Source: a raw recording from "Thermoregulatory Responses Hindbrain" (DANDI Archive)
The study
The authors image larval zebrafish hindbrain by two-photon microscopy, plane after plane, while a heating laser drives a slow, random temperature stimulus and the tail is tracked, to relate neuronal activity to temperature and thermoregulatory behaviour.

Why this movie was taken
It is one of many similar recordings, not chosen for what it shows and possibly uneventful. Fish05, 7 days post fertilisation, mitfa -/- (pigment-deficient), dorsal hindbrain, plane 10 of 30. Single grey panel: pan-neuronal nuclear GCaMP6s (elavl3-H2B:GCaMP6s); round spots are neuronal nuclei, brighter as calcium rises. The vglut2a-mCherry channel is not shown. One horizontal plane, 1 µm pixels, 400 x 400; 197 frames, 0 to 493.3 s, about 2.5 s apart. Each averages 6 raw frames, so faster changes are blurred; nuclear signal is slow. Light smoothing, fixed contrast, no added motion or bleaching correction; Z stabilisation was enabled during acquisition. View may be rotated or mirrored. Warming runs throughout: 22.1 °C at 0 s, 27.1 at 80 s, then fluctuating between 25.3 (260 s) and 27.8 (290 s); other peaks near 140, 200, 350 and 440 s, dips near 110 and 480 s. Tail movement (outside the image) was detected at 167 s; small ones may be missed.

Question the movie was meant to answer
Does activity of hindbrain neurons in this plane vary with temperature or tail movement, and if so where and when?

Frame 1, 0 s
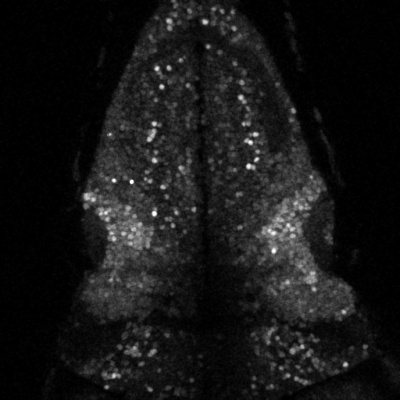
This is the hindbrain of a larval zebrafish, a bilaterally paired network that turns sensory input into motor commands. In other larval work, trigeminal neurons carry heat signals into the hindbrain, where ON- and OFF-type cells encode warmth and its rate of change before reticulospinal neurons drive the tail. The experiment asks whether neurons here follow a fluctuating temperature, or swimming, as calcium entering during firing brightens nuclear GCaMP6s seconds later.

The medulla appears to taper caudally away from the broad end, its halves separated by a cell-free midline. Toward the broad end, dense packs of small nuclei on both sides are probably cerebellar and eminentia granularis granule cells, with more scattered nuclei beyond them probably belonging to the optic tectum. Nucleus-poor lateral patches are probably neuropil, where axons and dendrites meet.

At 22.1 °C, the coolest point, most medullary neurons are dim, while a minority are bright, several of them in longitudinal columns on either side of the midline, in keeping with the hindbrain's known columnar organisation. These cells may be tonically active, or cool-responsive, but a single frame cannot separate high calcium from strong indicator expression. Cells that fade or brighten as warming begins will help distinguish these.

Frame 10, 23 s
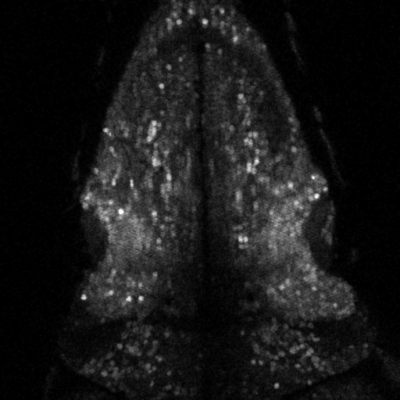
Small groups of hindbrain neurons fire at different times during early warming, rather than the whole network rising with temperature. In the probable cerebellar lobe on one side, a lateral cluster brightens by 5 to 8 s and fades by 15 s, probably a brief burst slowed by nuclear GCaMP6s. A neighbouring pair of medullary neurons switches on by 8 s and stays bright to 20 s, without an obvious counterpart across the midline. Several cells in the opposite lobe are active by 20 s. These staggered, one-sided events look more like spontaneous or motor-related activity than a shared heat response, though a single warming ramp cannot settle that.

Most column neurons remain bright to 20 s, so they are not strongly silenced by early warming; a few caudal cells fade.

At 23 s the brain itself shifts along its long axis, smearing nuclei and doubling the pair. The fish probably made a small movement that tail tracking missed, so brightness changes there cannot yet be read as firing.

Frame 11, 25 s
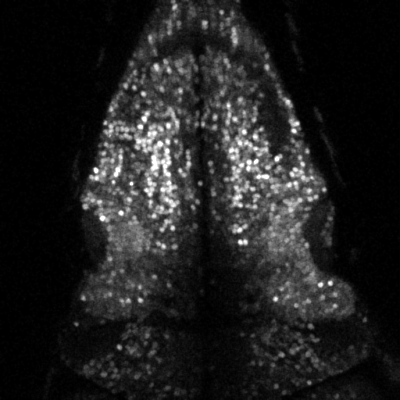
A large share of medullary neurons on both sides of the midline is now active together, within one or two frames of the brain shift. Nuclei are round again in the rostral medulla, where the paired neurons are back in view, but those toward the caudal end are still drawn into streaks and the brain sits about 2 µm from its place at 20 s. Column brightness has nevertheless doubled while the tectum has hardly changed, so widespread calcium entry explains the change better than motion, although a small focus change could contribute. This supports an undetected movement at 23 s, with the slow nuclear signal now reporting the associated firing.

Recruitment is regional. The longitudinal columns fill in, and lateral cells join, including rows on one side, while many cells beside the midline stay dim. The probable tectum and most cerebellar granule cells hardly change; a few cells in one lobe brighten.

Temperature is only climbing gradually, so this abrupt step looks motor-related, mixing motor commands with sensory feedback or arousal. Warming may still have triggered the movement. Decay over coming frames would fit a burst; persistence would suggest a lasting change of state.

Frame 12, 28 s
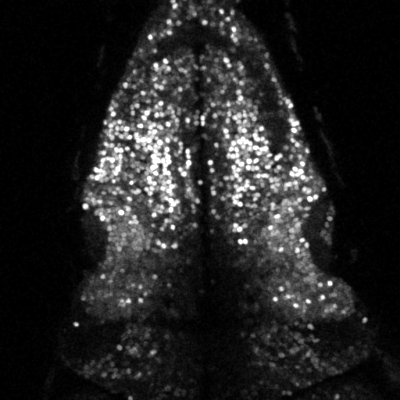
Calcium is still climbing in the medulla about 5 s after the brain shift, and the active population is spreading. The columns on both sides brighten further, more lateral cells join, and nuclei toward the caudal end light up. Short rows flanking the midline, faint at 25 s, are now bright on both sides, so some of the near-midline cells join late. Slow nuclear calcium entry after a burst could explain the continued rise, as could sustained firing.

The probable tectum and most granule cells change little, although a few more cells in one cerebellar lobe and one bright cell at each lateral edge of the brain stand out. This selectivity argues against a general brightness change and fits a brain-wide motor or arousal event better than gradual warming.

The caudal nuclei that were streaked at 25 s are now round, so refocusing probably contributes to the apparent increase there. The decay that would separate a burst from a lasting state has not begun.

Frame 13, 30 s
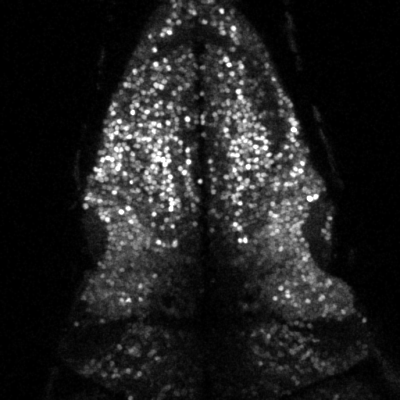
The medullary response has probably passed its peak, about 7 s after the brain shift, and is starting to decline unevenly. On both sides, many neurons in the dense columns are dimmer than at 28 s, and the short rows flanking the midline have lost much of their brightness, so these late joiners are also among the first to fade. Staggered decay fits neurons that fired for different lengths of time, or cleared nuclear calcium at different rates, after a shared burst.

The population is far from baseline, however. The columns still stand out, one cell on the midline stays bright, and toward the caudal end more nuclei are bright on one side. Some of these gains are doubtful, because nuclei are sharper and their arrangement differs caudally, suggesting that the brain is still settling in depth. The bright cells at the two lateral edges have also dimmed, and several granule cells have faded.

A decline while temperature is still climbing favours a transient motor or arousal event over direct heat tracking, but one frame is not yet a trend.

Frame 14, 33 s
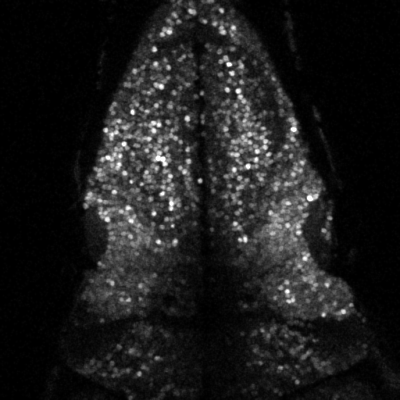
The medullary population is now clearly switching off. For a second frame running, neurons dim on both sides of the midline, about 10 s after the brain shift and 5 s after the peak. The dense columns break up into scattered bright cells, and the near-midline rows fade further. Most nuclei keep their positions and the granule-cell region does not dim with them, so falling calcium explains this better than lost focus.

Such a decay fits a brief, shared burst followed by calcium clearance and slow indicator unbinding, rather than a lasting change of state. Because temperature is still rising, these cells are not simply tracking warmth, though a response to a warming transient, or warmth triggering the movement, remains possible.

Some neurons hold out: a tight cluster in one column and the midline cell stay bright, perhaps through continued firing or tonic activity. In one probable cerebellar lobe, a few granule cells near the edge brighten as the medulla fades, suggesting separate timing there.

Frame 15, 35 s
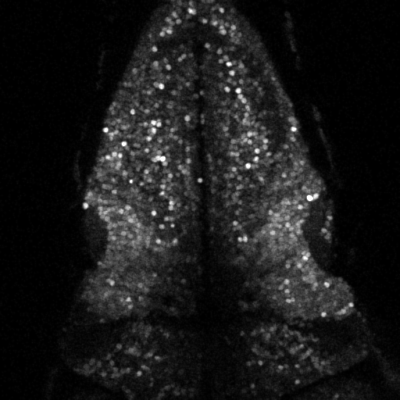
The medullary network is returning toward its earlier sparse activity, now in its third frame of decline, about 12 s after the brain shift. Neurons fade on both sides of the midline, especially in the mid-medullary columns and along the lateral margins, while nuclei stay sharp and in place. This strengthens the case for one shared burst followed by calcium clearance, with temperature still rising.

The fading uncovers cells that hold their signal for different reasons. The tight column cluster and a chain in the opposite column toward the caudal end were already bright before the burst, so they probably keep firing, or have high resting calcium or indicator expression. The midline cell and an isolated neuron rostral to the cluster were dark before the burst. The midline cell dims only slowly and the other hardly at all, which prolonged firing or unusually slow clearance explains better than high expression.

Activity elsewhere follows its own timing: one cell at the lateral edge of the medulla stands out sharply as its neighbours fade. In one probable cerebellar lobe, several bright granule cells dim while another at the edge brightens. The probable tectum barely changes.

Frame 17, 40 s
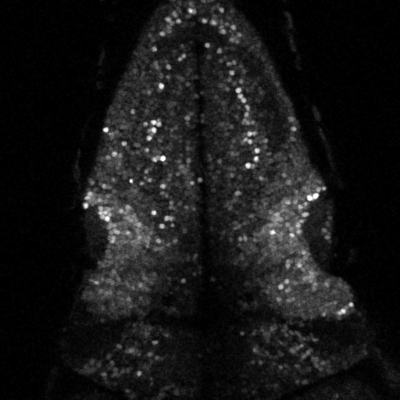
The burst in the medulla has largely cleared by about 17 s after the brain shift, leaving mainly a sparse set of neurons in the longitudinal columns. Most cells between the columns and along the lateral margins dim steadily through 38 s to 40 s while nuclei stay sharp. The column response has halved about every 3 s since 30 s, a plausible pace for slow nuclear GCaMP6s after firing stops, and temperature is still climbing, so these cells are not following its level.

The tight column cluster and much of the opposite chain stay bright, probably through tonic firing or high resting signal or expression. The midline cell is down to about half its peak, lagging its neighbours, and some chain cells nearer the caudal end have faded. The isolated neuron rostral to the cluster, dark before the burst, is still near its peak, so it probably goes on firing after the shared event.

Activity is now more prominent laterally: a small group beside the lateral neuropil on one side brightens at 40 s, a bright pair persists at the opposite margin, and edge cells in one probable cerebellar lobe brighten. Their staggered timing suggests local firing, possibly sensory or motor-related, rather than one shared thermal drive.

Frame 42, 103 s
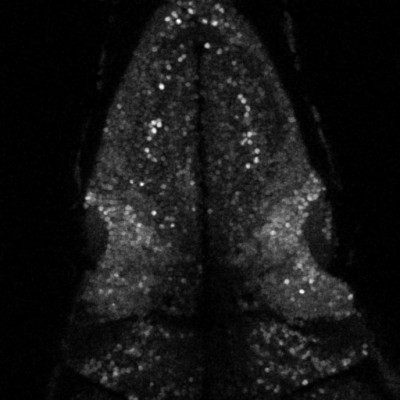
Through the end of the warming ramp, its peak near 80 s and the start of cooling, the medulla stays in its sparse state. No burst like the one at 25 s recurs, so nothing here suggests a shared response to temperature level.

The tight column cluster stays bright throughout, so tonic firing or strong indicator expression explains it better than thermal coding. The neuron rostral to it that lit up with the burst holds its signal to about 65 s and fades by 96 s, so it outlasts the shared event by more than half a minute. Three neurons on the inner side of the opposite column behave differently: dark at 60 s, they brighten together by 73 s, stay bright across the warm peak and fade from about 88 s. They could follow warmth, but later peaks must repeat it. A small, very bright neuron between the cluster and the granule-cell tissue also comes up between 50 and 70 s and then stays on; slow settling of the imaged plane could explain that. At 70 s some cells, including caudal ones in the opposite chain, vanish and return within a few frames, so a brief depth shift limits single-cell readings.

Laterally, marginal cells active at 40 s fall quiet, while different granule cells in one cerebellar lobe take turns. A few cells at one tectal margin brighten late. This turnover looks like local, probably spontaneous activity.

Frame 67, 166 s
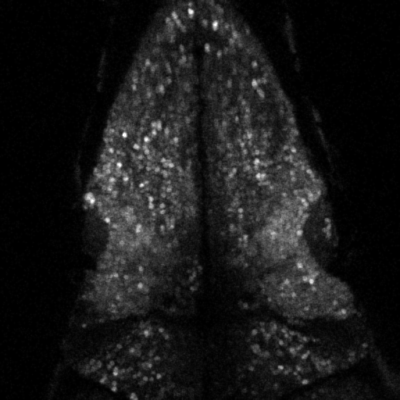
A second widespread activation of the medulla is under way at 166 s, within one frame of the tail movement detected at 167 s. Many cells on both sides brighten, more strongly in the lateral medulla on the tight cluster's side. Nuclei are streaked along the long axis, mostly caudally, as the moving tail tugs the brain, so single-cell changes there are unreliable. Laterally, several bright nuclei stay round, so calcium has probably risen. The probable tectum hardly changes, as at 25 s, strengthening the motor-related reading of that first burst.

The main event before this is one-sided. At 108 s, near the 110 s dip, about a third of the lateral medullary neurons on the tight cluster's side brighten within one frame, against roughly a tenth opposite, and fade by about 120 s. The brain does not shift, so this is probably local sensory or premotor firing, or a weak movement that tracking missed. A smaller group at the opposite lateral margin follows at 146 s, and a row on the cluster's side at 156 s. That row could be preparatory, but the larger 108 s event was not followed by a burst.

The three inner neurons of the opposite column light up together again from 131 to 148 s, around the 140 s peak, so a link to warmth gains some support. The small bright neuron rostral to the cluster stays on at both dip and peak.

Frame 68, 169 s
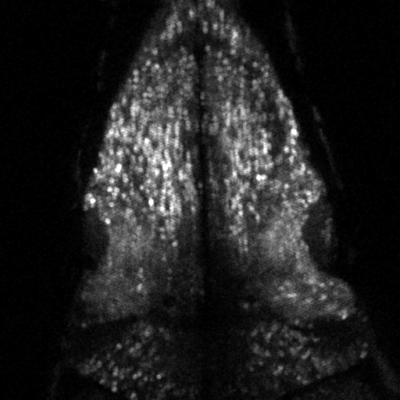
The tail movement detected at 167 s is followed by strong recruitment of the medulla on both sides. Within about 2 s, the longitudinal columns fill with bright nuclei, and cells along both lateral margins and toward the caudal end join. The 166 s frame caught the onset at most, and the side bias I stressed there has largely evened out.

The pattern resembles the 25 to 28 s burst, now with a recorded movement, which makes a swim-related signal the best reading of both. Motor commands, sensory feedback and arousal could all contribute, and warming could still influence when the fish moves.

Recruitment is again selective: much of the tissue beside the midline stays dim and the probable tectum does not brighten, while granule cells brighten mainly in one probable cerebellar lobe. Many medullary nuclei are stretched lengthwise, and a small group near the midline beside the cerebellum disappears, so the brain has probably also shifted in depth. That makes single-cell gains unreliable, but is unlikely to explain such widespread brightening.

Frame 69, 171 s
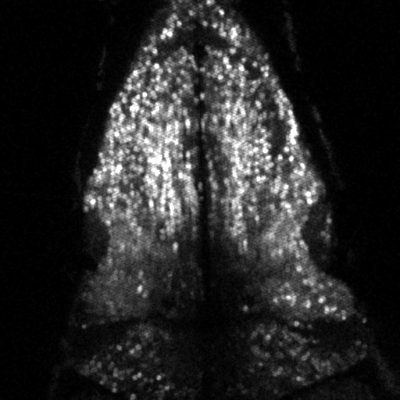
Medullary calcium is still rising about 4 s after the tail movement, and recruitment is spreading. Neurons on both sides brighten further, most obviously in the caudal half, where many dim cells at 169 s now stand out up to the caudal tip. Short rows and single cells flanking the midline also join. The first burst followed the same course, with caudal and near-midline cells joining about 5 s after the brain shift, so both probably reflect the same kind of swim-linked event. Slow nuclear calcium entry could produce this delay without later firing.

Refocusing contributes: caudal nuclei turn from streaks into round spots, and a cell near the midline beside the cerebellum reappears as the brain settles. It cannot easily explain the whole gain, because the still-streaked columns brighten too, while the probable tectum stays unchanged. Granule cells again stand out mainly in one probable cerebellar lobe, and several cells beside the lateral neuropil on that side appear.

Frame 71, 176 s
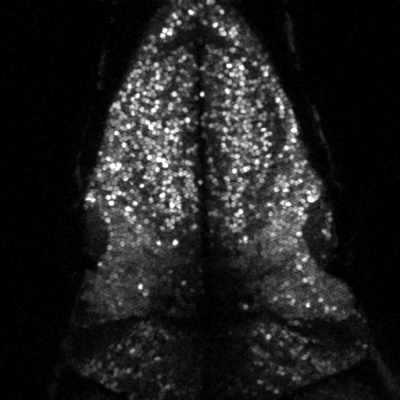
The medullary burst probably passes its peak during this interval and starts to decline by 176 s, about 9 s after the tail movement. Mid-medullary columns on both sides are less intense, although many neurons there and toward the caudal end remain bright. Decline began about 7 s after the first brain shift, so the similar timing supports a swim-linked burst followed by slow calcium clearance.

The brain is also settling: streaks shorten at 174 s and resolve into separate round nuclei by 176 s. The continuous bright columns I described at 169 to 171 s were therefore partly neighbouring nuclei blurred together. A changing depth, which also alters some tectal cells, means that not all of the dimming can be assigned to calcium.

One caudal midline cell brightens by 174 s and stays bright as the columns fade, and a cluster at one lateral margin remains strong, suggesting longer firing or slower clearance. Granule cells in the active cerebellar lobe fade.

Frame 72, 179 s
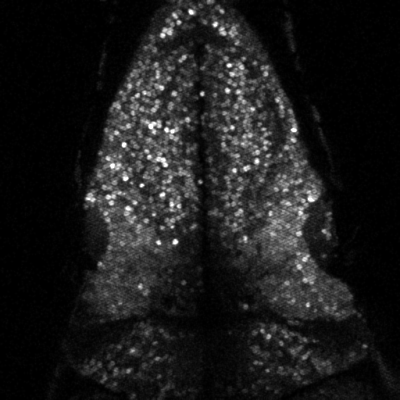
The medulla is now clearly switching off, about 12 s after the tail movement. Neurons dim on both sides of the midline, most strongly through the dense mid-medullary columns, leaving scattered bright cells. Most nuclei keep their positions, and the probable tectum and granule-cell tissue do not dim as a whole, so falling calcium now explains the change better than the brain settling. The first burst was also fading at this delay, which supports a shared, swim-linked event followed by slow clearance of nuclear calcium.

Decay is again uneven. The tight column cluster, a second small group rostral to it and a few cells in the opposite column stay bright, as do the caudal midline cell and those near the caudal tip. Tonic firing, longer bursts or strong indicator expression could explain this. Several granule cells in the active cerebellar lobe fade, while a small group beside the adjacent lateral neuropil holds or brightens slightly, suggesting local timing.

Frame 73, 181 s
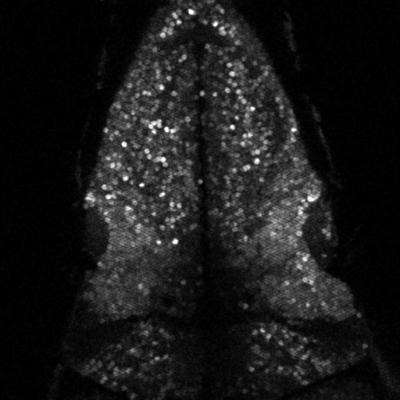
The medullary burst keeps clearing, about 14 s after the tail movement. Neurons dim on both sides of the midline for another frame, most clearly in the lateral medulla on the tight cluster's side and in the caudal columns, and the dense population gives way to separate bright cells. The remaining nuclei stay round and in place, so calcium clearance explains most of the fall. The first burst was similarly sparse at this delay, again fitting a shared swim-linked event rather than activity that follows temperature.

The column cluster and the group rostral to it stay bright, while the caudal midline cell dims a little. Against the trend, a cell just beside that midline cell and two in the opposite column brighten. They may be firing late or separately, although a few probable tectal cells also change, so a small depth shift is possible. Granule-cell tissue as a whole does not follow the medulla's decline.

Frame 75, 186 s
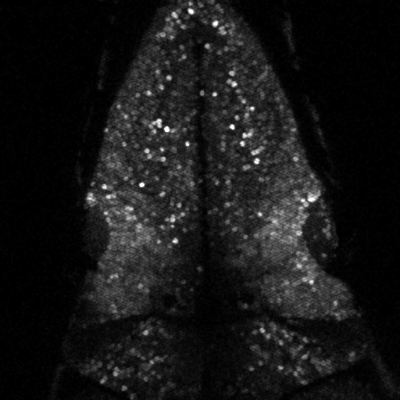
The second medullary burst has now largely cleared, about 19 s after the tail movement. Most neurons between the columns and along the lateral margins dim through 184 s and again by 186 s, leaving a sparse pattern much like the one left about 17 s after the first brain shift. Two such similar time courses support swim-linked firing followed by slow calcium clearance.

The neurons left bright form a column on each side. The tight cluster persists, though some members fade, and several opposite-column cells hold, probably by tonic firing or high resting signal. The group rostral to the cluster now fades, so its persistence at 181 s was only slower decay.

One neuron near the midline on the cluster's side brightens at 184 s and further at 186 s, so it probably fires separately or late. A few granule cells in both cerebellar lobes also brighten by 186 s, but tissue detail there and near the caudal tip shifts slightly, so a small depth change could contribute.

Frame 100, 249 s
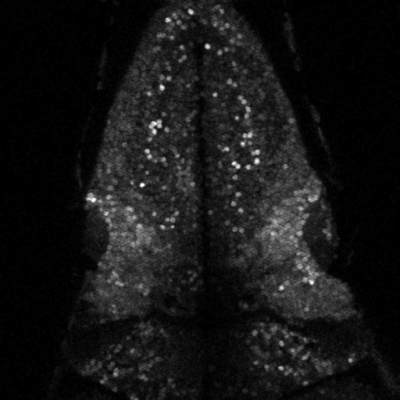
The medulla settles back into sparse activity as temperature passes the 200 s peak and then falls toward its 260 s low. No widespread burst appears at the peak or during cooling, so neither warm nor cool temperatures recruit a large shared population here. That leaves movement as the best explanation for both earlier bursts.

Residual activity clears at different rates. The near-midline neuron that brightened by 186 s falls by 191 s, flares weakly near 199 and 214 s and is silent by 221 s, while a bright cell beside the tight cluster fades between 200 and 216 s. The cluster and opposite column persist through the cooling, again favouring tonic firing or strong expression.

The three inner neurons of the opposite column come on together at 201 s, at the warm peak, and go off by about 224 s, but they switch on again at 239 s and are still bright at 249 s, while temperature falls. A third warm peak suits a warm response; this activation in the cool does not. Their smooth, shared rise and fall points to real firing rather than changing depth. A marginal group on the opposite column's side stays bright to 216 s, then dims; delayed clearance or local firing would fit it as well as warmth.

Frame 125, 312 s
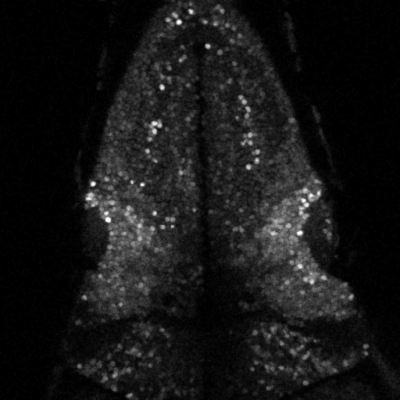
The medulla stays in its sparse state through the low near 260 s, the rapid warming to the 290 s peak and the cooling after it. No widespread burst appears, so even this largest recent temperature swing does not recruit the shared, swim-linked population. The tight cluster and the main opposite column persist, again favouring tonic firing or strong expression.

The three inner neurons of the opposite column stay bright through the coolest part, dip slightly near 270 s, recover by 280 s and then switch off together by about 284 to 292 s, just as temperature reaches its highest point; they are still dark at 312 s. Active at the low and silent at the peak, they reverse the pairing seen at 80, 140 and 200 s, so neither a warm-responsive nor a cool-preferring label fits. A slow rhythm of their own is more likely.

Cells beside the lateral neuropil brighten on both sides at 282 s, fade by 292 s and return at 312 s. Paired firing is possible, but a few cerebellar and probable tectal edge cells reappear with them, so the imaged depth probably shifts back and forth. They do not follow the single temperature peak.

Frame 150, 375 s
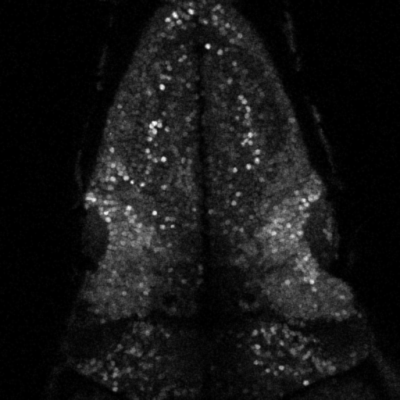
The lateral medulla fires one side at a time as the 350 s temperature peak passes, while the large swim-linked population stays silent. At 350 s, lateral neurons on the opposite column's side brighten within a frame or two, about 20 of them, with few on the tight cluster's side, and fade by 355 s. At 375 s the pattern is reversed: a marginal patch on the cluster's side and a row running inward from it light up with little opposite. The patches lie at matching positions across the midline, so these are probably two mirror-image groups that take turns. One fires at a peak and the other in cooling, so local sensory or premotor activity, perhaps biased to one side, fits better than temperature level. If the row resembles the one at 156 s, which preceded a swim, the next frames can test that.

The small bright neuron at the inner end of this row is the one that has been on since about 60 s. Its brief dip at 365 s comes with a field-wide flicker in the imaged depth, which also changes the tight cluster and opposite column between 332 and 365 s, so it is not a response to cooling.

The three inner neurons of the opposite column switch on together from 327 to 335 s, near a small dip, and are mostly dark at the peak.

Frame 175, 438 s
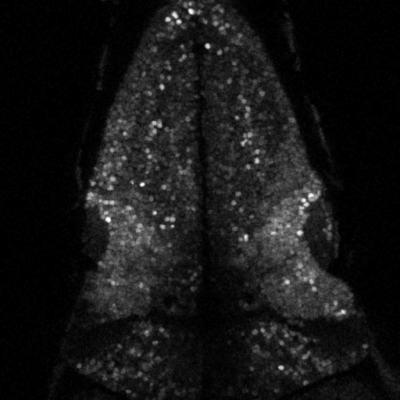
The lateral medulla again activates on one side and then the other, with no shared burst. Near 420 to 423 s, as temperature dips, lateral neurons on the opposite column's side brighten, with only a weak response on the tight cluster's side. By 438 s, as temperature nears its 440 s peak, the cluster's side lights up instead: many marginal nuclei quiet at 428 s now stand out, with no comparable group opposite. The 375 s row had faded by 385 s with no widespread activation following, which weakens the idea that it prepared a swim. With bouts on either side in warm and cool periods, alternating local sensory or premotor firing fits better than coding of temperature level. The latest could still be an early or weak motor event.

Cells beside the neuropil flare on the cluster's side at 385 s and on both sides at 408 s, fading between. The field-wide depth flicker probably contributes, but the tight cluster persists throughout. The three inner neurons of the opposite column are on together from about 378 to 395 s and then dark, including near the warm peak. Near the midline on that side, the pair that fired at 8 s brightens again by 428 s and stays bright.

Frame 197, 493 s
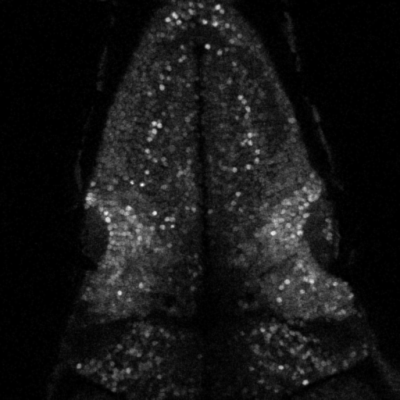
The hindbrain ends the recording in its sparse state, with no shared burst through cooling and the dip near 480 s. Lateral activity changes sides once more. The cluster-side neurons active at 438 s fade by 456 s, and at 466 to 471 s a compact lateral group on the opposite column's side, about 19 neurons, brightens with almost none across from it. A few cluster-side cells return at 483 s and are quiet by 493 s. This looks like intermittent firing that switches sides, not the start of a swim-linked event or a warmth code.

The three inner neurons of the opposite column brighten together from about 458 to 468 s, during cooling, but have gone dim by the dip itself, so they do not prefer cool. The small bright neuron at the inner end of the lateral row stays on; its frame-to-frame dips follow the field-wide depth flicker. Beside both lateral neuropils, more nuclei stand out by 493 s. Cooling could contribute, but so could the same flicker, as cerebellar detail changes with it.

Overall, movement explains the two large bursts best; no group repeatedly follows temperature, though weak tuning remains possible.

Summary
The hindbrain integrates sensory input and sends motor commands to the spinal cord; in other larval work, heat signals reach it through trigeminal neurons. Here, most medullary neurons stayed dim, while a sparse bilateral set of column neurons was bright at 0 s and, in much the same arrangement, at 493 s. Twice, this quiet state gave way to widespread bilateral activity. The first followed a brain shift at 23 s, probably an undetected movement: the medulla lit up by 25 s, peaked near 28 s and had largely cleared by 40 s. The second began around the tail movement detected at 167 s, peaked at 171 to 174 s and had largely cleared by 186 s. Both fell by half about every 3 s, which fits shared swim-linked firing followed by slow clearance of nuclear calcium. The probable tectum was largely spared. Between and after the bursts, the lateral medulla fired briefly on one side or the other, three inner neurons of one column switched on and off together, and other small groups took turns, while later warm peaks and cool dips brought no comparable burst.

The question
The movie answers partly. Activity in this plane varies strongly with movement: both sides of the medulla respond at 166 to 186 s, around the detected tail movement, and at 25 to 40 s, after a brain shift that only suggests one. In another fish of the same set, several recorded tail movements brought similar shifts of 1 to 2 µm and a widespread rise, which supports that reading. Tissue motion distorts single cells at 23 to 25 and 166 to 174 s, but round, bright nuclei at 28 to 33 and 176 s support real calcium rises. With one recorded movement, motor command, sensory feedback and arousal cannot be separated. No group repeatedly follows temperature across the 140, 200, 290, 350 and 440 s peaks or the 260 and 480 s dips. After the first ramp, across about 960 candidate nuclei, correlation with temperature was no commoner than with the same temperature record shifted in time, although an added 20 % change per 0.6 °C would have shown in about three quarters of them. Weaker or rate-dependent tuning, and warmth triggering movement, remain possible. A recurring field-wide depth flicker, seen even in the tectum, limits single-cell readings.

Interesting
1. The lateral medulla fires one side at a time: on the tight cluster's side at 108, 156, 375 and 438 s, and at the mirror position opposite at 146, 350, 423 and 468 s, so the eight clearest bouts change sides each time. Only the 156 s bout was closely followed by a burst. In other larvae, hindbrain turning circuits alternate between sides, and turn-tuned cells also occur in rhombomeres 4 to 6 (PMC4841782), so this could be a turn bias or weak one-sided motor activity; local sensory input is an alternative. I am fairly sure the bouts are one-sided, less sure that they alternate; ventral-root recording on both sides and unilateral ablation could test it.

2. Three neurons on the inner side of the opposite column switch on together, starting at about 73, 131, 201, 239, 327, 378 and 458 s. The first three fall near warm peaks, but the group is also on through the 260 s dip and off at the 290 s peak, so warmth is an unlikely driver. Their synchrony is fairly certain, their role unknown; eye tracking and a longer recording at constant temperature would show whether they follow gaze or an internal rhythm.

3. Column neurons stay bright at 22.1 °C and during later warmth. They could be tonically active, perhaps supporting posture or gaze, or simply express more indicator. Voltage imaging or electrophysiology, plus a calcium-independent nuclear marker, would separate these. Granule cells in one probable cerebellar lobe also respond more than their counterparts in both bursts, but two events are too few to tell turn direction from depth.

